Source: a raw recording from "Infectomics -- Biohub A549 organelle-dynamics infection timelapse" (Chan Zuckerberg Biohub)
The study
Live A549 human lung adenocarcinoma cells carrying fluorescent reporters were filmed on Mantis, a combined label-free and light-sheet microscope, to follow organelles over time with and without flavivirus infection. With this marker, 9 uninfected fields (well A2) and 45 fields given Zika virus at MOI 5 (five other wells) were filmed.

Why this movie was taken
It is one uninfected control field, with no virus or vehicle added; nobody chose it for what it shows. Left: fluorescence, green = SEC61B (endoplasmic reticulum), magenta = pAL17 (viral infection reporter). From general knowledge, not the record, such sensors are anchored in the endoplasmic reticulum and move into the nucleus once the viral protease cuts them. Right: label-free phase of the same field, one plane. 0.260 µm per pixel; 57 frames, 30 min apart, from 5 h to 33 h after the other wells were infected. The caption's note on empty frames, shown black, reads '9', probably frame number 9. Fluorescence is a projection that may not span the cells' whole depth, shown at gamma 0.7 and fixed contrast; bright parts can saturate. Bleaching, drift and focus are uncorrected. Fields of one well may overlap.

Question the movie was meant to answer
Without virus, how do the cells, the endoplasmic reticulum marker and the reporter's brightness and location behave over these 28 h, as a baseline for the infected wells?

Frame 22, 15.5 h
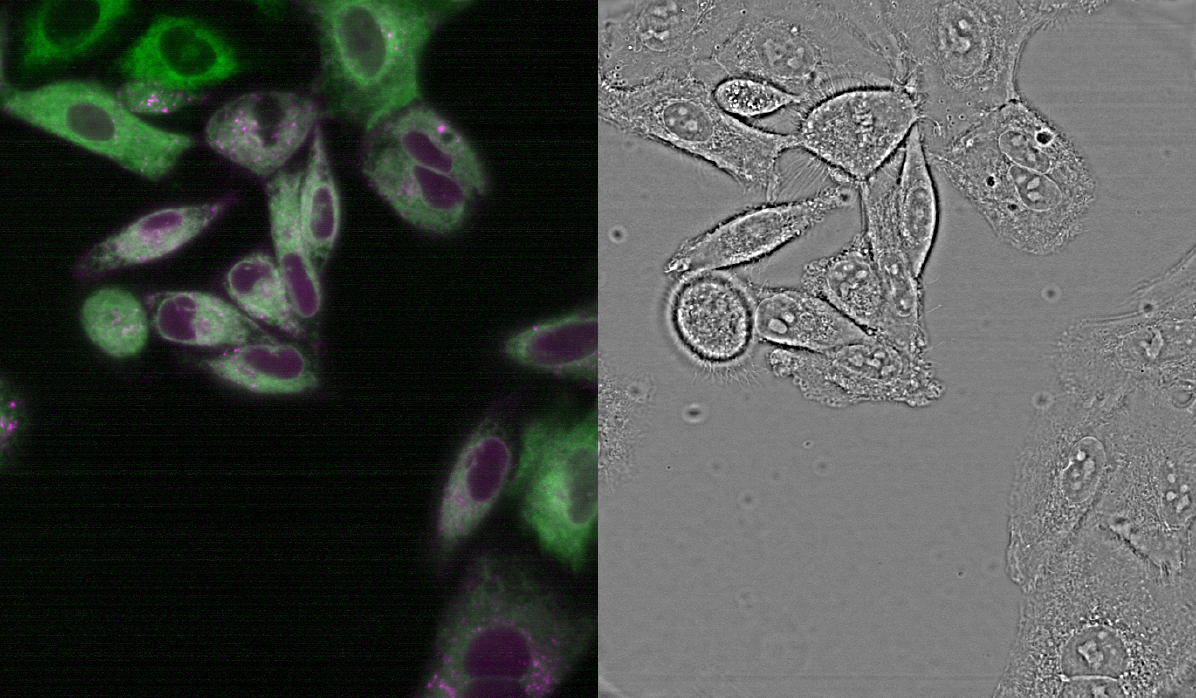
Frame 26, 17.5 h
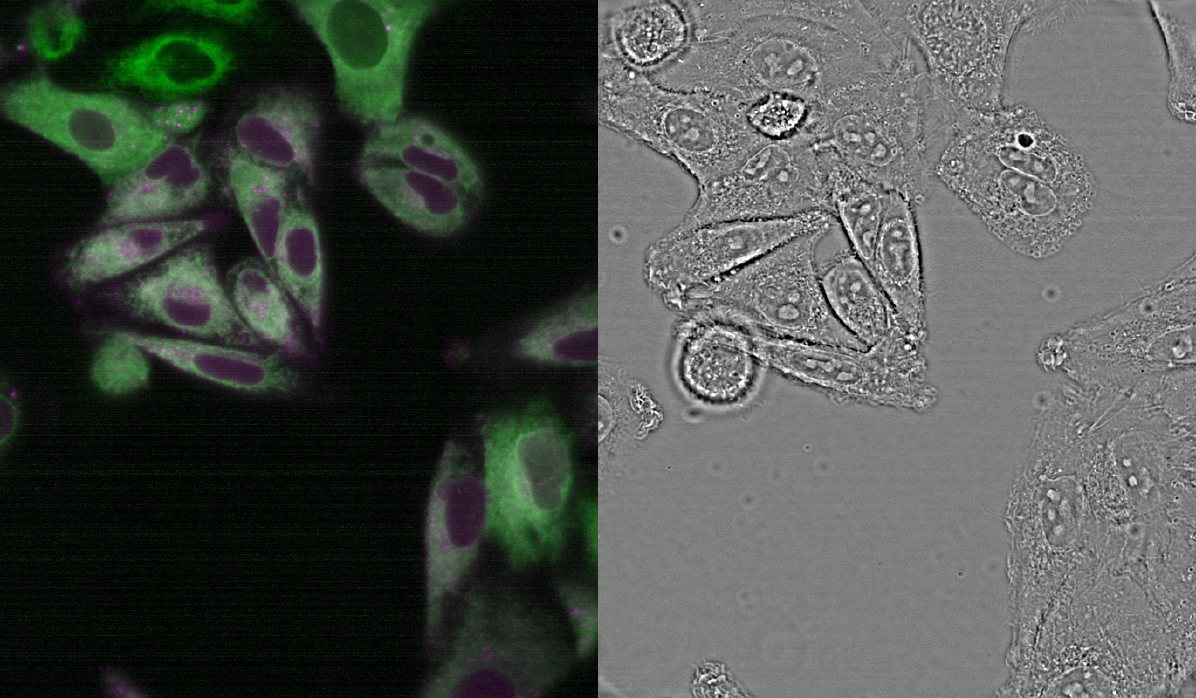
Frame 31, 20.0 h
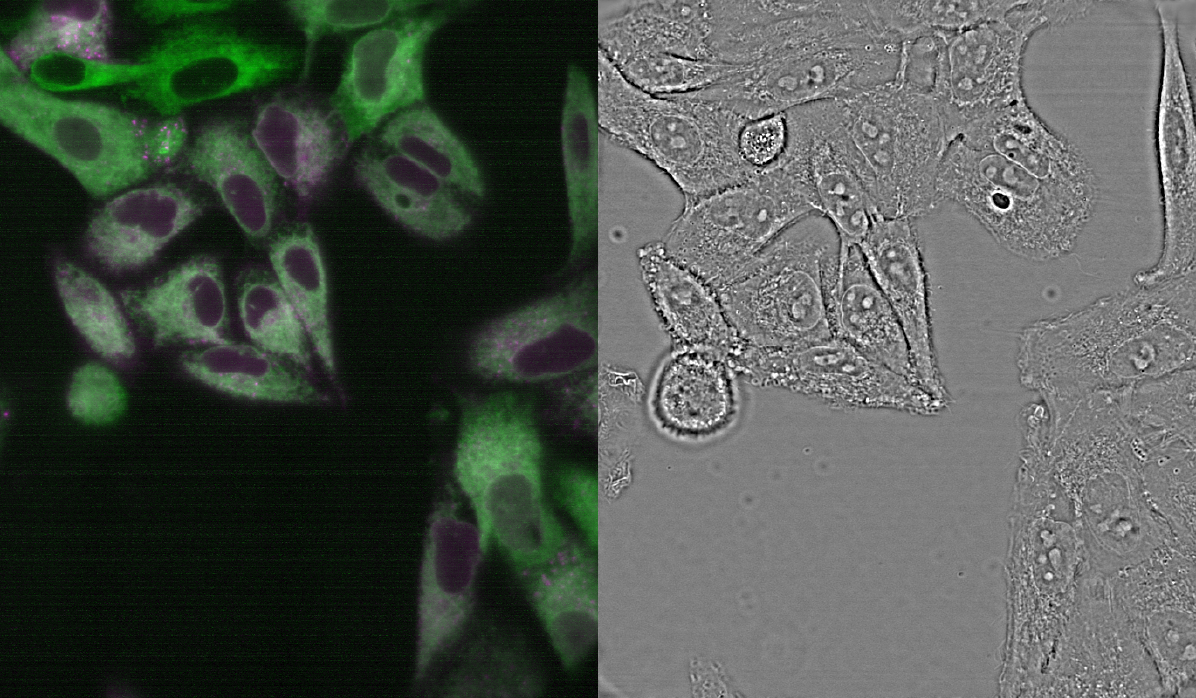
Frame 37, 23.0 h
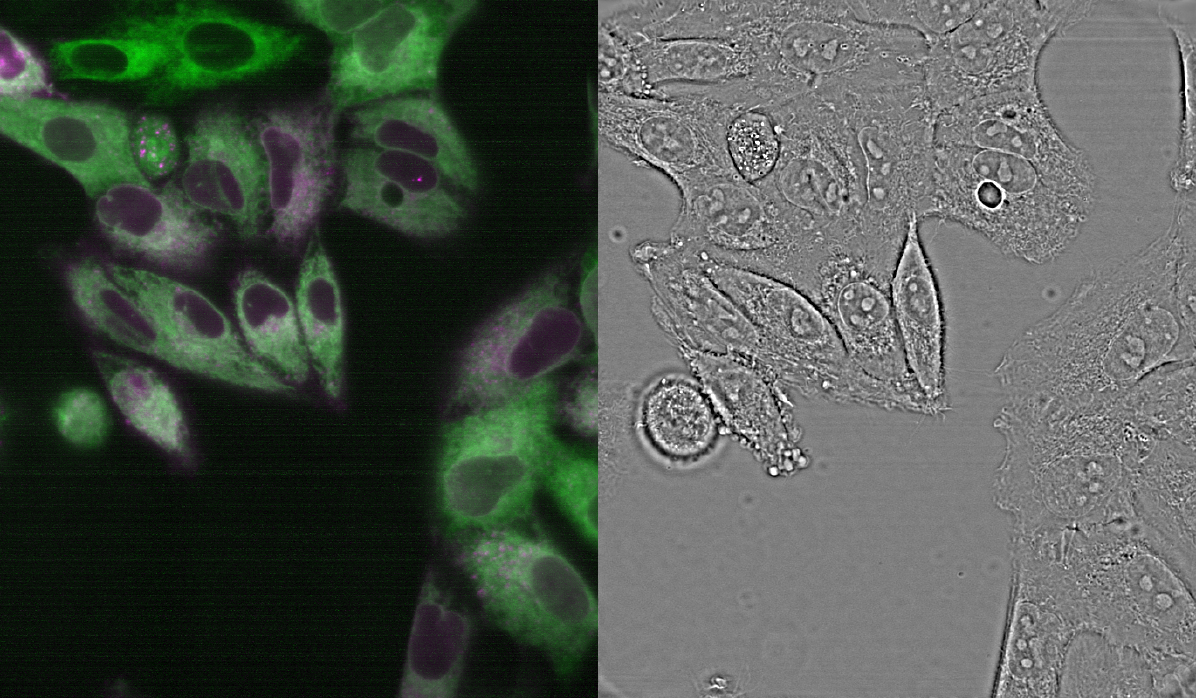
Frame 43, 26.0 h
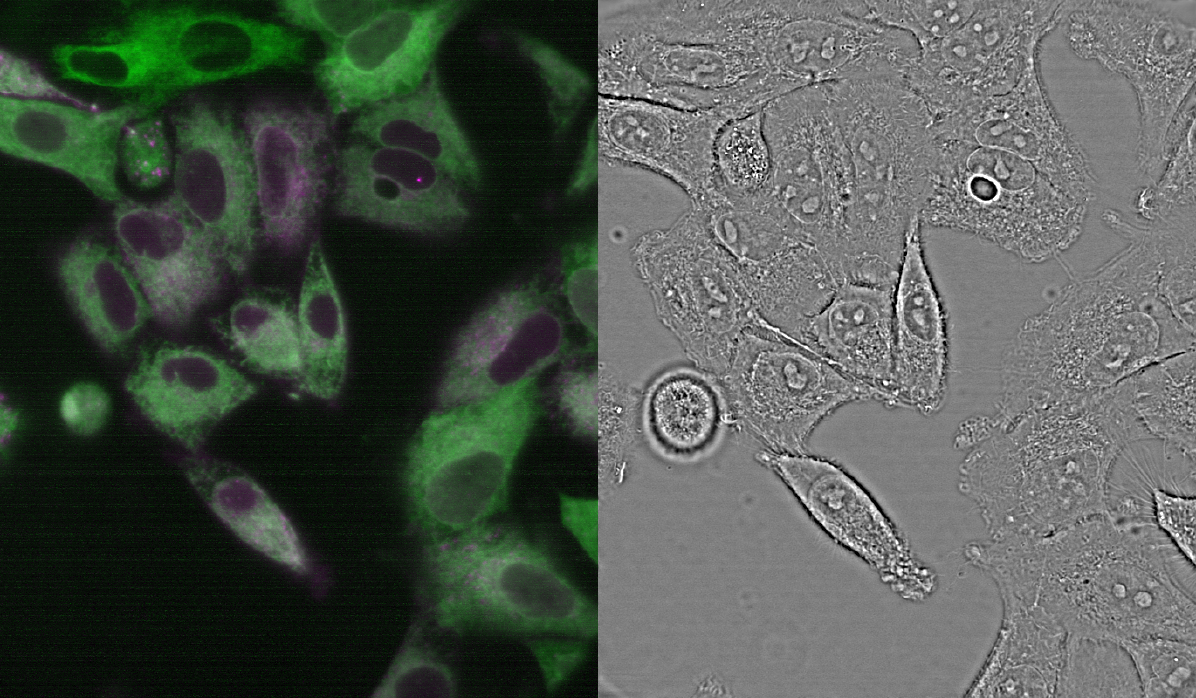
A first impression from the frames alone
Multinucleate cell stays round for about 13.5 h, then polarises its ER to one side hours before abrupt breakup. Seen: the cell with several nuclei rounds at 15.5 h, never shows a chromosome-shaped gap, collects SEC61B into a one-sided mass from about 23.5 h, and fragments at 29.5-30.0 h. Nearby clear divisions took about an hour or less. Inference: extra centrosomes could hold it in mitosis, but failed exit or detachment also fit. The unusual part is that ER collapse precedes fragmentation by about 6 h and might forecast death.

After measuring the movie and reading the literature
Multinucleate cell stays round, then breaks apart
In an uninfected culture, one cell with at least three nuclei rounded up, stayed round for about 14 hours, showed its internal membranes bunched to one side for about the last 6 hours, and then broke into pieces; whether it was stuck in division could not be tested.

What cannot be tested comes first: there is no DNA, spindle or caspase label and no z-stack, so whether this cell was in mitosis, and why it died, is inference. What is seen concerns one cell.

A spread cell with three or four nuclei sits at the left of an island in this uninfected control. At 15.0 h its nuclei are visible; at 15.5 h it is a smooth sphere on retraction fibres, with no nuclear outlines. It is intact to 29.0 h and in fragments at 29.5-30.0 h, so it was round for about 14 h. A phase-ring detector held it for 31 detections, the last three debris; none of 81 other tracks in this field, fov2 and fov4 passed 4. The detector is blind in fov0 and fov5, and fov4 overlaps this field.

From 23.0-23.5 h its ER is one-sided: 95th percentile/median rises from 1.20-1.35 to 1.36-2.03, and the centroid offset roughly doubles or triples until 28.5 h. A second measure, brightest/median, agrees at frames 38, 39 and 42-44 but falls back towards baseline at 40, 41 and 45-49. The mass appears in the reporter channel too, so it is not specific to SEC61B.

Projection could have shaped both findings. The fluorescent disc covers 0.54-0.87 of the phase outline, against 0.88-1.04 in 10 of 11 control measurements, so after the first frames it probably misses the equator. Chromosomes could be missed, and part of the mass and of the shrinkage could reflect height or rotation. Steady focus in neighbours does not rule this out. Projection cannot explain the 14 h of rounding, which is seen in phase.

Prolonged mitotic arrest followed by apoptosis-like death is the best explanation, about 40%. Abrupt rounding, fibres and lost nuclear outlines favour it. Against it, no chromosome gap appears at frames 22-23, when the section was nearly equatorial. Death without mitosis (30%) and slippage within the sphere (20%) stay open. Multinucleation is not sufficient: 2 of 3 multinucleate cells seen to round divided within about 1.5 h.

That one-sided ER forecasts death is not supported: 1 of 3 rounded cells with lasting one-sided ER fragmented. The other two, in a Zika field, re-spread or stayed whole, though infection alters ER by itself.

The record is silent and has no paper. No literature paper was opened. Abstracts describe death after long mitosis in drug-arrested cells (PMC3006339, PMC6120658). This is a single well-tracked case, probably of a known kind.

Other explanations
1. Detachment or slow death without mitosis, about 30%. For: no chromosome gap, disc/ring falling from about 0.7-0.8 to mostly 0.54-0.72 after frame 38. Against: abrupt rounding, fibres, loss of nuclear outlines, 13.5 h of smooth shape at the island edge.
2. Mitotic slippage inside the sphere, then death, about 20%. For: reorganised ER from 23.5 h, ring-like structures at frames 45-49, lower darkest/median in 40-49. Against: no clear re-formed nuclei, no re-spreading.
3. Other, including light damage, about 10%. Neighbours under the same light divided. PMC10620154 (abstract only) reports light-prolonged mitosis.
Separate question, the mass: an optical-section or rotation effect, about 25%. For: projection off the equator, disc/ring changes over the same frames. Against: mass persists over 11 frames in both channels, neighbours' focus index steady at 0.0125-0.0143 in frames 36-48. The focus test covers the neighbours, not the sphere's height.
Wrong cell followed: not supported; tracked by eye frame to frame.

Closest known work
No paper was opened; only the record was read. All below are abstract openings from searches, so "not reported elsewhere" is not claimed.
Nearest: PMC3006339 (not opened): in drug-induced mitotic arrest, cells die or slip by competing pathways. Same: long arrest, then death. Differs: drug-induced; the abstract opening mentions no ER marker.
PMC6120658 and PMC4868679 (not opened): Mcl-1 loss as apoptotic timer in long mitosis. Same: delay before apoptosis. Differs: molecular timer, no ER readout seen.
PMC8656038 (not opened): review, mitotic catastrophe as death linked to delayed mitosis.
PMC3208627 and PMC6422193 (not opened): tetraploidy or extra centrosomes and multipolar mitosis or mitotic catastrophe. Differs: centrosomes are not visible here.
PMC13337110 (not opened): tubular ER gathers round centrosomes at mitotic entry. Differs: normal and early, not late and one-sided.
Left as possibly new: the late one-sided ER in one rounded cell, with its meaning untested.

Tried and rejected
The first tracker jumped to a neighbour from frame 26; its values after frame 25 were discarded and the sphere re-measured from hand seeds. A loose ring detector linked unrelated debris and was replaced by a stricter one, blind in fov0 and fov5; those were checked only by eye at sampled frames. A second control sphere that fragmented was looked for by eye in main and fov2 and not found. A dying-looking cell in fov4 was a division. No calls remained for further measurement or for opening papers after the check.

